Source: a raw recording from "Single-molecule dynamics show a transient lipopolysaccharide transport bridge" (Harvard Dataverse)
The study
The authors film single dye-labelled subunits (LptA, B, C, D or E) of the machine that carries LPS from the inner to the outer membrane, in bacteria inferred to be live Escherichia coli, under several genetic and drug conditions.

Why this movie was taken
It is one of many recordings in an arabinose series (dose labels 0, 1, 5, 15, 30; concentrations unknown). Cells carry inducible LptC(G153R), a mutant with disrupted binding to LptA; this is dose label 1. Yellow to white: labelled LptC, the inner-membrane-anchored subunit (tag and dye unknown), by TIRF, which lights only the cell side next to the coverslip. Blue: cell bodies from one inverted phase-contrast still taken about 22 s earlier and repeated in every frame, so it cannot show change and may be offset. No stimulus is recorded. 150 frames, 0.10 s apart, are the first 15.2 s of a 51 s recording. The field is a spot-rich 30.7 µm crop, 0.080 µm per pixel, smoothed, background-subtracted, with fixed contrast and no bleach or drift correction. Brightness and spot counts cannot be compared between movies. Spots can vanish by bleaching, blinking or leaving the lit zone; some may be dye on the glass.

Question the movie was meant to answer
How do single labelled LptC molecules behave in cells given this dose of arabinose to induce LptC(G153R)?

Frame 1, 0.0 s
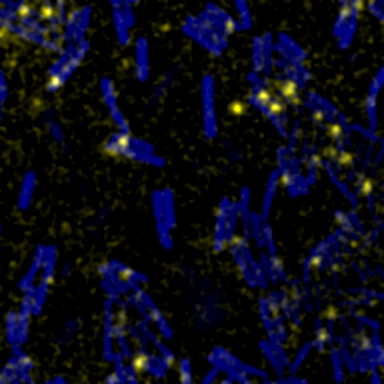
These E. coli move LPS from the inner membrane, where its synthesis is completed, to the cell surface. Known work describes an ABC transporter, LptB2FG, that uses ATP to extract LPS and pass it to LptC, which is held in the inner membrane by a single helix. LptC's periplasmic domain hands LPS to LptA, and LptA joins LptC to LptD/E in the outer membrane, forming a bridge. An LptC locked into a bridge should be nearly immobile, whereas a free LptC or an unbridged transporter should diffuse in the inner membrane. LptC(G153R) binds LptA poorly, so it could occupy transporters without completing bridges. The movie asks how labelled LptC behaves at this arabinose dose; the background does not say whether the label is on the mutant or on another LptC copy.

At the start, a few compact LptC spots lie on or beside cells, mostly in the crowded groups, while many isolated cells have none. This fits sparse labelling and says little about total LptC. Fainter haze along some cells could be fast-moving LptC blurred during exposure, out-of-focus dye or autofluorescence. One bright spot in a cell-free gap is probably dye on the glass. Mobility, and hence bridging, cannot be judged from one frame.

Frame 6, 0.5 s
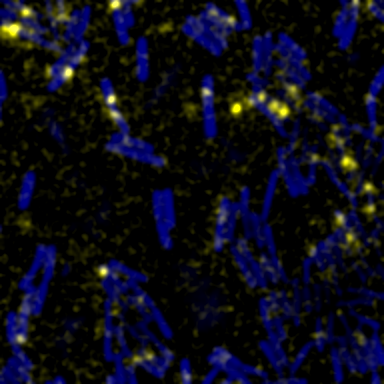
Many labelled LptC molecules change place or come into view within these cells on a sub-second scale, which fits subunits diffusing in the inner membrane outside a complete bridge. In the angled cell pair, the LptC spot at the junction between the cells held until 0.1 s and faded into haze; at 0.4 s two spots lie side by side in the upper cell, 2-3 µm from the junction, and they move apart by 0.5 s. A simple inner-membrane protein such as TatA-GFP diffuses at about 0.13 µm²/s in other work (PMC4276291), or a few tenths of a micrometre in this time, so these are more likely other molecules coming into the lit zone than the first one relocated. The bright cell-free spot stays put, so stage drift does not explain the changes, and dye on the glass remains its likeliest source.

Other LptC pauses: a spot appeared in an isolated, previously empty cell at 0.2 s and another settled at a cell tip in the lower group, each staying nearly in place through 0.5 s. They might be bridged, but a few tenths of a second is too short to separate bridging from slow diffusion or confinement at a pole. G153R's role cannot be isolated without comparison.

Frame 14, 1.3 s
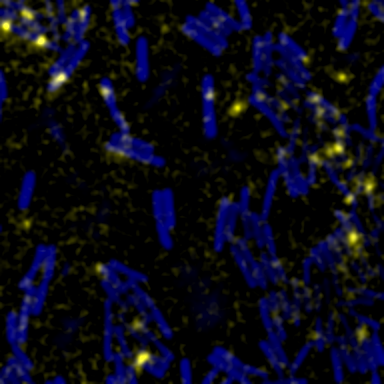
Labelled LptC shows mixed behaviour: some molecules barely move for several tenths of a second, while others creep along the membrane. In the thin upper cell of the angled pair, one LptC stays near mid-cell from about 0.6 to 1.1 s, then is lost. A second LptC, in view since 0.4 s, moves about a micrometre toward the opposite pole in small steps and is near it by 1.3 s. The two coexist, so the polar spot is a separate molecule that diffused there. LptC at the tip of the lower group stays close to the pole throughout, though it shifts a few tenths of a micrometre and dims, so polar confinement is at least as likely as binding.

In the crowded cells to the right, LptC spots shift and regroup between frames, as expected of unbridged subunits, although overlapping molecules could mimic this. The LptC in the isolated cell is dark at 0.9 s and back by 1.0 s about 0.4 µm away, by blinking or a brief excursion, so its disappearance need not mean release from a bridge. Dwell times here are therefore minimum estimates.

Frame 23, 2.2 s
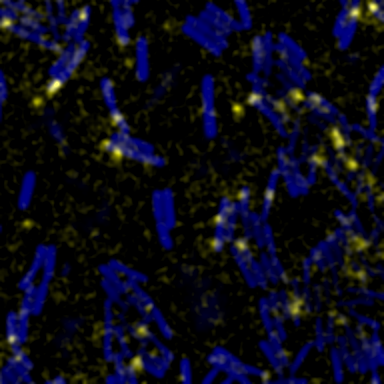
Labelled LptC keeps two behaviours, but only a few molecules are truly held. In the upper part of the right-hand groups, one LptC has stayed at one point on a cell since about 0.8 s, scattering by little more than the fixed dye on the glass, and another at a cell end farther down this side has not moved since the start. These are the best candidates for LptC anchored to something, a bridge included, although dye on the glass beneath a cell would look the same.

In the thin cell of the middle group, previously dark, LptC appears at 1.5 s, moves about 0.9 µm toward the upper end by 2.0 s and has turned back by 2.2 s, as a subunit diffusing slowly in the inner membrane would.

In the thin upper cell of the angled pair, LptC lingers at the pole from 1.3 to 2.0 s. A second spot appears farther along at 2.0 s while the polar one is still present, so these are probably separate molecules rather than one that travelled. The LptC at the lower group's tip is lost by 1.6 s, and bleaching or blinking would explain this as well as release. The contribution of G153R remains unresolved.

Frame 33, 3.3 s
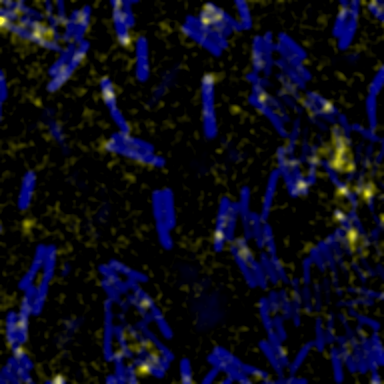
LptC held at a pole can move away again, so polar dwelling here is reversible and need not mean a bridge. In the thin upper-left cell, LptC sits at the pole from about 2.4 to 3.1 s, and by 3.3 s the spot lies nearly a micrometre inside. If it is one molecule, it was probably weakly bound or lingering by chance.

In the isolated upper-centre cell, LptC changes little from 2.6 to 3.0 s, then reaches the pole by 3.3 s, as expected of a subunit diffusing in the inner membrane.

In the crowded right-hand group, LptC signal repeatedly splits, narrows and spreads within one cell-sized patch, probably several molecules roaming one envelope that the phase still missed. LptC also shows up in a previously dark upper cell cluster within a few tenths of a second, too fast for synthesis; entry into the lit zone or dye recovery fits better.

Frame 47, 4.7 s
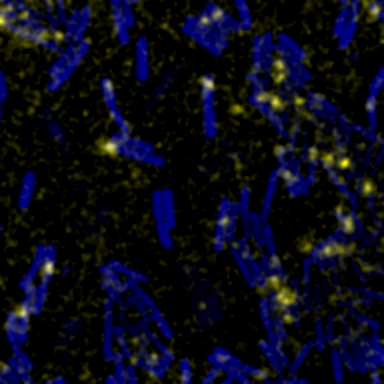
Labelled LptC still divides into molecules that dwell and molecules that roam, and the clearest dwell ends in the right-hand groups, where LptC at one cell end is lost in a single step at 3.9 s after almost four seconds without measurable travel. A bridge or another anchored state would fit, but so would dye on the glass under the cell: a cell-free spot at the left behaves the same way, holding still for about 4 s and vanishing in one step at 4.6 s. Loss alone therefore cannot report unbinding.

Near one cell tip in the left part of the middle group, LptC stays within about 0.3 µm from 3.3 to 4.5 s, a looser dwell that slow diffusion or polar confinement could give. By 4.7 s the tip is nearly dark and a spot lies over a micrometre inside; another LptC was seen in this cell at 3.8 s, so release is not established.

In the angled pair's upper cell, the LptC that had moved inward drifts back to the pole by about 4.0 s. In the lower cell, LptC pauses at 4.0-4.2 s and then slides toward the junction-side pole over 4.3-4.7 s in small steps, as expected of one subunit leaving a brief stop. LptC in the isolated upper-centre cell fades from its pole and is back by 4.5 s.

The large right-hand patch breaks into separate spots, supporting several mobile molecules.

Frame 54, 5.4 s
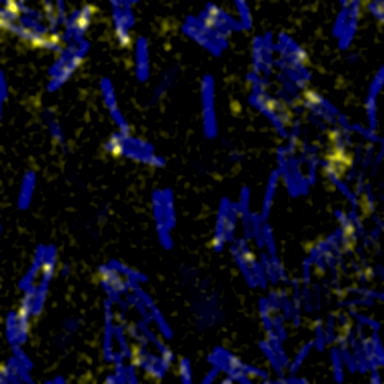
LptC keeps both dwelling and roaming, and a long dwell is now in the lower-left group: LptC that appeared beside the cell-free gap at about 4.2 s is still there at 5.4 s. It wanders over a few tenths of a micrometre, much more than dye fixed to the glass, so very slow diffusion or confinement fits better than a rigid bridge. In the top cell left of centre, LptC appears at 4.8 s and edges toward the nearby pole; at 5.1-5.2 s a second spot lies about a micrometre nearer that pole while the first is still present, so the bright polar signal at 5.3-5.4 s is probably another molecule.

In the right-hand group, a compact LptC spot stays close to one place until about 5.1 s, then a broad, changing patch replaces it by 5.2-5.4 s. Release of that molecule is possible, but arrival of several mobile ones would look the same.

Farther down this side, another patch fades almost completely between 4.7 and 5.1 s. Such joint loss suggests LptC, or an envelope carrying it, left the lit zone rather than independent bleaching. LptC in the isolated upper-centre cell also fades from its pole by 5.3 s, for unknown reasons.

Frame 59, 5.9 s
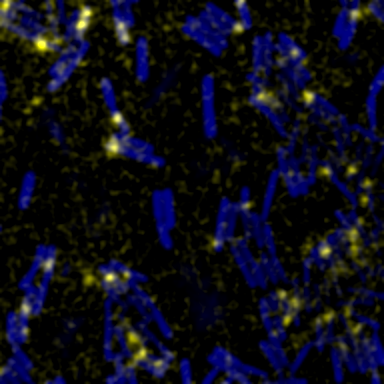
Long-lived and quickly moving LptC still coexist, but the long-lived molecules are seldom motionless. Beside the gap in the lower-left group, LptC is still present at 5.9 s, about 1.7 s after it appeared, having wandered up to half a micrometre about its mean position. Another LptC stays close to a cell end in the upper right-hand group. Slow diffusion, a transporter without LptA or polar confinement could each account for them better than a rigid bridge.

In the angled pair, LptC appears in the upper cell at 5.5 s and shifts about half a micrometre toward the junction by 5.9 s, while signal at the lower cell's pole persists and resolves into two or three spots at 5.5-5.7 s, so several molecules share that cell end.

In the right-hand group, the broad patch resolves into two spots, fades by 5.8 s, and separate spots follow nearby, as expected of several mobile LptC molecules.

In the middle group's left cell, signal leaves the tip, appears over 1.5 µm inside 0.1 s later, and returns by 5.7 s. That is probably too fast for one membrane protein, so different molecules are likelier here.

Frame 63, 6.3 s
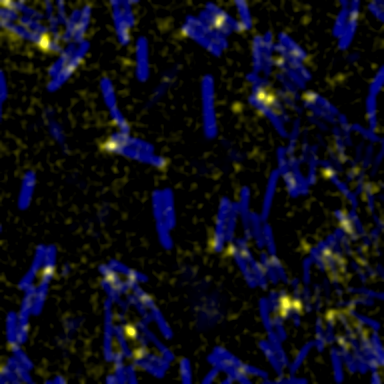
Labelled LptC keeps roaming in most cells, while several molecules gather or slow at the lower end of the right-hand crowded groups. There, scattered LptC at 5.9-6.0 s gives way to two or three bright spots close together by 6.2 s, still there at 6.3 s. Capture by partners would sharpen the spots this way, but so would slower diffusion, chance crowding or deeper entry into the lit zone; 0.1-0.2 s cannot show bridging.

Farther up this side, a compact LptC spot spreads into haze by 6.1 s and only weakly re-forms, as mobile subunits would. LptC at the upper right-hand cell end shifts about half a micrometre toward the edge, nearly vanishes at 6.1-6.2 s, then reappears near its earlier place, which suits a brief excursion, though blinking is possible. Nearby, one LptC on the left edge of this group has kept its position since 5.6 s and is joined by a second, separate spot at 6.1 s, so a stiller, possibly bound molecule lies beside moving ones.

In the angled pair, LptC near the junction dims to near absence by 6.3 s. The lower cell's polar LptC persists as another spot appears at its opposite pole, so these are separate molecules.

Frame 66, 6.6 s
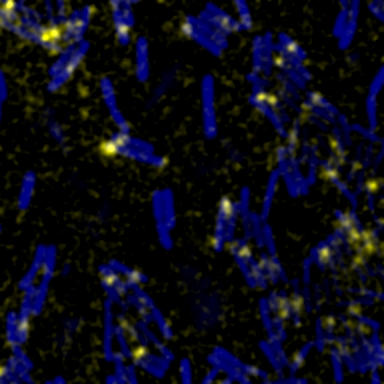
The gathering of LptC at the lower end of the right-hand groups fades briefly, which leaves partner capture neither shown nor excluded. The bright spots persist to 6.4 s, dim at 6.5 s and are mostly haze at 6.6 s. Renewed diffusion of several unbridged subunits would do this, as would retreat from the lit zone; one hazy frame cannot show that the molecules dispersed.

Higher on this side, one LptC holds its place and sharpens from 6.4 to 6.6 s, while its neighbour near a cell tip gives way to scattered spots within 0.1 s, so bound-like and mobile molecules lie within a few micrometres of each other.

In the left cell of the middle group, LptC appears at the upper pole by 6.5 s and stays at 6.6 s while faint signal marks the opposite pole, again suggesting separate molecules. LptC at the lower cell's pole in the angled pair persists but has shifted several tenths of a micrometre since 5.5 s. The steadiest hold now is on the left edge of the upper right-hand group, where LptC has barely moved for a second; being away from a free cell pole, it is harder to explain by polar confinement.

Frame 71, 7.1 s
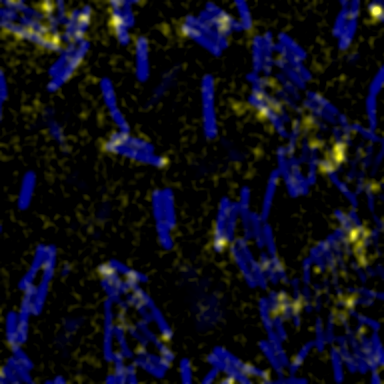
Labelled LptC leaves some of its resting places within 0.1-0.3 s of one another, so many dwells look too short for lasting bridges, although bleaching also ends them. At the junction-side end of the lower cell in the angled pair, LptC stays bright to 6.8 s and dims; at 7.0 s one spot lies at the end and another about a micrometre inside, and by 7.1 s both are haze. The earlier bright spot was probably more than one molecule, at least one of which moved off.

In the upper right-hand group, two neighbouring LptC spots part after 6.8 s: one slides away along the cell, while the other keeps its place to 7.1 s, about 1.5 s in all. A mobile and a bound-like molecule side by side on one cell patch argue that the stillness is a property of the molecule, not of the microscope or the cell.

At the lower end of the right-hand groups, the faded gathering brightens again at 6.7 s at the same place, so those molecules had not dispersed far.

In the left cell of the middle group, LptC leaves the upper pole by 6.8 s while the already occupied lower pole brightens and holds to 7.1 s, supporting separate molecules. Another LptC lingers at a cell end in the lower group at 6.8-7.0 s, so binding or polar confinement still occurs alongside roaming.

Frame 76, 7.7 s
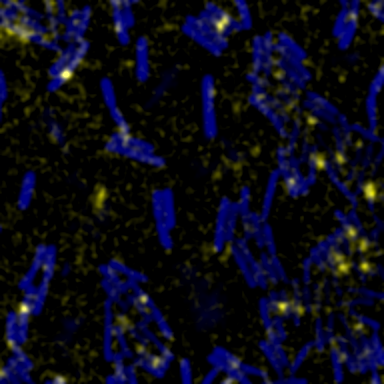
Several labelled LptC molecules spread apart within the right-hand group, while others a few micrometres away stay held, so bound-like and mobile LptC still coexist. A compact cluster there lasts to 7.3 s, broadens into an arc by 7.4 s and is four or five separate spots by 7.7 s. Unbridged subunits diffusing in the inner membrane would do this, and it argues against one tightly held assembly, although bleaching and new arrivals could contribute. At the lower end of these groups, by contrast, the earlier gathering is bright and compact again at 7.3-7.5 s.

Just above the dispersing cluster, one LptC stays within about half a micrometre from 7.2 to 7.7 s as its bright neighbour breaks up. In the lower group, LptC along a cell side, hazy at 7.1 s, is compact again at 7.2 s and stays within about 0.4 µm through 7.7 s. Its position away from a pole makes polar confinement less likely, leaving a bridge, a transporter without LptA or slow diffusion.

The polar LptC in the middle group's left cell and at the lower group's cell end is largely lost by 7.3 s, so those holds were brief or their dyes went dark.

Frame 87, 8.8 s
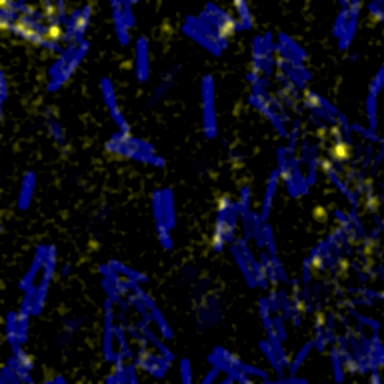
LptC keeps mixing dwells and roaming, and one member of the cluster that dispersed in the right-hand group stays in its neighbourhood. It remains within about half a micrometre from 7.7 to 8.8 s while its neighbours shift or disappear, but it wanders by about 0.3 µm, so slow diffusion or a loosely confined transporter fits better than a rigid bridge.

In the middle group's left cell, LptC brightens at the lower pole by 8.2 s, signal extends along the cell at 8.4-8.7 s, and spots mark both poles by 8.8 s. Nearly 3 µm apart, these are probably separate molecules, some mobile.

In the angled pair, LptC near the junction from 8.0 to 8.4 s shifts about half a micrometre up the upper cell; the spot at the lower cell's end at 8.6 s is probably another molecule, hazy by 8.8 s. The lower group's side-held LptC is lost by 8.2 s, after about 1.2 s.

A spot in the right-hand cell-free gap, present since about 7.9 s, stays fixed to less than a tenth of a micrometre, probably dye on glass. Immobility alone cannot show a bridge, but this fixed dye gives a yardstick that most lingering LptC on cells fails to match.

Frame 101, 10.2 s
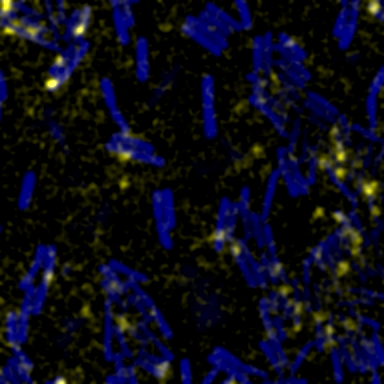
Labelled LptC continues to mix dwelling and roaming, and the longest continuous dwell seen at a pole is in the middle group's left cell, where confinement competes with binding as the explanation. LptC there has been near the lower pole since about 8.1 s, some 2 s by 10.2 s, while the upper pole goes dark by 9.0 s. It strays by a few tenths of a micrometre, and its varying brightness could mean short excursions or replacement by other molecules.

In the right-hand group, bright LptC stays nearly still to about 9.8 s, with a neighbour alongside from 9.4-9.7 s, breaks into weaker spots by 10.0 s and partly re-forms by 10.2 s. A short hold amid several mobile subunits fits this better than a single stable bridge. At the top of the upper right-hand group, a fainter LptC appears at about 9.3 s and stays almost as still as dye on glass through 10.2 s, a better candidate for an anchored molecule.

In the lower upper-left cell, polar LptC is present from 9.3 to 9.7 s, nearly absent at 10.0 s and back at 10.2 s, so its loss was not lasting release. The right-hand cell-free spot remains fixed, supporting dye on glass.

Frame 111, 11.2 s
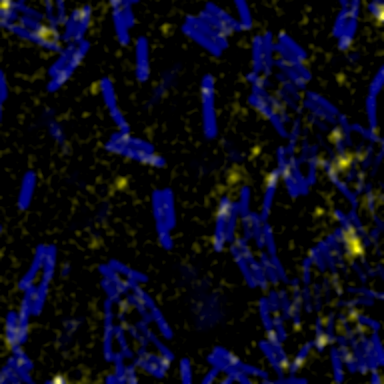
LptC keeps exchanging places without settling into one lasting state, and two long dwells end. In the middle group's left cell, signal stays near the lower pole until about 10.5 s, roughly 2.4 s in all, then weakens. By 11.0-11.2 s LptC lies near the opposite end, but the interrupted signal cannot show whether it travelled there or is another molecule. In the right-hand group, LptC that has lingered since about 7.7 s around the place where the cluster dispersed brightens at 10.7-10.8 s and is lost by 11.0 s. Signal stayed within a few tenths of a micrometre for about 3 s, with a faint spell at 9.3-9.5 s, so replacement by another molecule is possible, and bleaching or leaving the lit zone would end it as well as release.

A new dwell begins in the thin cell of the middle group: LptC appears near the upper end by 10.6 s and barely moves through 11.2 s. LptC in the isolated upper-centre cell, by contrast, starts at the pole at 10.8 s and is about a micrometre inside by 11.2-11.3 s, as a diffusing subunit would be.

About 2 µm from the lost right-hand spot, a diffuse patch becomes a bright elongated signal by 11.2 s, probably several subunits or a moving one rather than a single immobile bridge.

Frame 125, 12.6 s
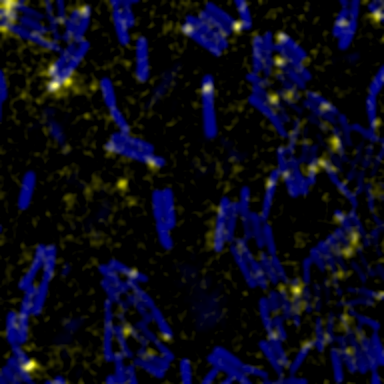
A few labelled LptC molecules linger for seconds while most keep roaming, but the lingering ones creep rather than stay fixed. In the thin cell of the middle group, LptC remains near that cell's upper end from 10.6 to 12.6 s, about 2 s, dimming at 12.4 s and easing a few tenths of a micrometre inward. LptC in the isolated upper-centre cell also persists: after its move inward at 11.3 s it drifts back toward the pole by 11.7 s and then inward again. Both scatter two to three times more than dye fixed to the glass, so slow diffusion, perhaps of an LptA-free transporter, fits better than a rigid bridge; polar confinement or replacement remains possible.

In the right-hand group, the elongated LptC signal broadens by 11.7 s, resolves into adjacent spots by 11.9 s and is haze by 12.4 s, supporting several mobile subunits. Just above, LptC appears by 11.9 s and stays in place to 12.6 s.

In the upper cell cluster, LptC appears at several sites by 12.1 s, probably separate molecules. The dye-like spot in the right-hand cell-free gap is lost by 11.7 s, after about 3.7 s and in one step, probably by bleaching, a reminder that loss need not mean unbinding.

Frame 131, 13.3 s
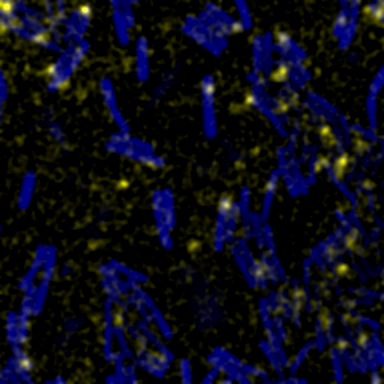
Some labelled LptC stays in view for over two seconds, moving slowly, while nearby LptC changes places within a frame or two. In the thin cell of the middle group, LptC is nearly dark at 13.0 s, returns close by at 13.1 s and is a little farther from the cell end by 13.3 s. Over some 2.7 s it has moved about 0.8 µm along the cell, so it was not fixed at the end. The dark frame could be blinking, though the steady dye spots on the glass have not winked in this way, so a brief excursion out of focus or out of the lit zone is as likely. LptC in the isolated upper-centre cell also persists, likewise drifting within a few tenths of a micrometre.

In the right-hand group, LptC holds until 12.9 s and weakens by 13.0 s, when another spot appears nearly 2 µm away and then stays. The two briefly coexist, so they are probably separate molecules. In the middle group's left cell, LptC appears at the upper pole by 12.9 s, blurs and sharpens again by 13.3 s, as local mobility or confinement would produce without requiring a bridge.

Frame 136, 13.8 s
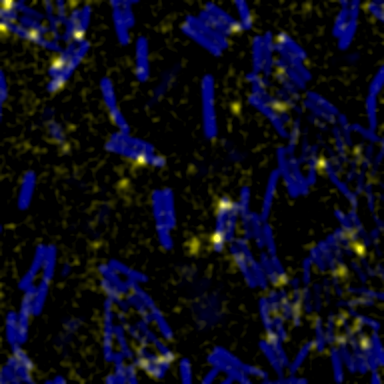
Two long-followed LptC molecules are lost almost together. In the isolated upper-centre cell, LptC fades at 13.4 s and is dark by 13.8 s. In the thin cell of the middle group, it weakens at 13.4 s and is dark at 13.5 s. Both had been drifting slowly, and neither is seen moving away at the end, so bleaching, a dark dye state or loss from the lit zone fits as well as any change of binding; these lifetimes remain minimum estimates.

In the middle group's left cell, LptC dims at the upper pole as signal builds at the lower pole, but both poles are bright by 13.7 s. At about 2.7 µm apart, they are probably separate molecules, not one travelling the cell.

In the right-hand group, several neighbouring spots reduce to one that stays put and sharpens from 13.6 to 13.8 s, as slowing or capture would produce, though loss of overlapping mobile neighbours could do the same. In the angled pair, LptC appears near the far end of the lower cell at about 13.3 s and has slid roughly three-quarters of a micrometre inward along its side by 13.8 s, as an unbridged subunit would.

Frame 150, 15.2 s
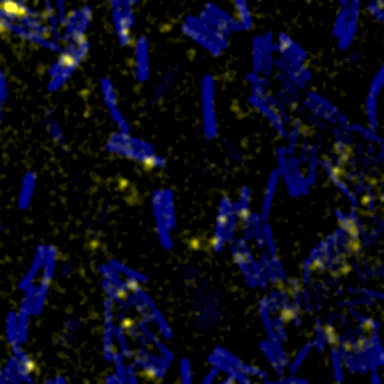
LptC ends this excerpt as it began, with lingering and mobile molecules side by side; trackable LptC on cells moves about as fast in the second half of the excerpt as in the first, near 0.05 µm²/s. In the angled pair, LptC lingers on the lower cell's side to 14.5 s, dims at 14.7 s, and slides about a micrometre back toward the far pole by 15.2 s. Its path is continuous, so a pause followed by renewed slow diffusion fits better than replacement.

In the lower upper-left cell, LptC stays within about half a micrometre from 14.3 to 15.2 s, away from the poles, but drifts steadily along the cell, so slow diffusion fits at least as well as binding. In the middle group's left cell, the lower pole goes dark at 14.0 s and is bright again by 14.3 s, too fast for transit from the other pole; blinking or local excursions are likelier.

The right-hand group's compact spots are lost or diffuse by 14.3 s, weakening the capture suggested earlier. Which dwells are true bridges, and G153R's effect on them, remains unresolved without comparison recordings.

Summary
E. coli moves LPS to its surface through LptB2FG, which uses ATP to extract LPS and pass it to membrane-anchored LptC. LptC hands LPS to LptA, which links to LptD/E in the outer membrane. A bridged LptC should be nearly immobile, as an inner-membrane protein becomes when a colicin couples it to the outer membrane (PMC5852019); an unbridged one should diffuse. LptC(G153R) binds LptA poorly.

From 0.0 to 15.2 s, most trackable LptC moved slowly, at a median of about 0.05 µm²/s, with no difference between the first and second halves. Many lingering molecules crept: in the thin middle-group cell LptC travelled about 0.8 µm between 10.5 and 13.4 s, and in the isolated upper-centre cell LptC wandered up to a micrometre between 10.8 and 13.4 s. A few were nearly as still as dye on the glass, at 0.0-3.9 s in the right-hand group and 0.8-3.0 s and 5.6-7.6 s in the upper right-hand group. Other LptC regrouped within 0.1-0.3 s, and a right-hand cluster dispersed between 7.3 and 7.7 s. Fixed cell-free spots also vanished, in single steps after about 4 s, so loss is not a readout of release.

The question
The movie answers in part: at this dose, labelled LptC is mainly mobile, with a small still minority. Of 123 tracks on cells lasting at least 1 s, about 7% were as still as dye on glass; linking favours slow molecules and misses blurred ones, and some still spots could be dye under cells. Stillness could be a bridge, an LptA-free transporter stuck elsewhere, or dye; slow drift suits an unbridged transporter or confined diffusion. In two uninduced recordings the still share was 22-24%, and in one at dose 15 it was 8%, as expected if G153R removes bridges. But two other dose-1 recordings gave 8% and 32%, the latter from 37 tracks with a different file date, so the comparison is suggestive only. A firm answer needs many recordings per dose, knowledge of which LptC carries the label, and bleaching controls.

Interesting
1. Most long-lived LptC creeps instead of stopping, at about 0.05 µm²/s, against 0.13 µm²/s reported for TatA-GFP (PMC4276291). This could be LptC moving with the whole LptB2FG transporter, or short binding events averaged over each exposure; 0.1 s exposures and the curved envelope also lower the apparent rate. Confidence is low to moderate. Faster imaging, and comparison with a lone LptC helix and with labelled LptB, would separate these.

2. LptC on cells sometimes goes dark for a frame or two and returns nearby, as in the thin cell at 13.0-13.1 s. The four brightest cell-free dye spots showed no dark frame while steadily lit, so brief movement out of the lit zone or blurring is as likely as blinking. Confidence is low, since dye on glass may behave differently from dye on protein. Fixed cells would show the dye's own blinking.

3. Two isolated cells, the small one at the left and a short one near the top, show no LptC spot in any of the 150 frames, while the isolated upper-centre cell does in about half. Sparse labelling, focus or uneven expression could explain this; in other work, low arabinose can induce cells all-or-none (PMC7971005). Confidence is low. Count molecules per cell over the full recording, alongside a promoter reporter and total LptC staining.

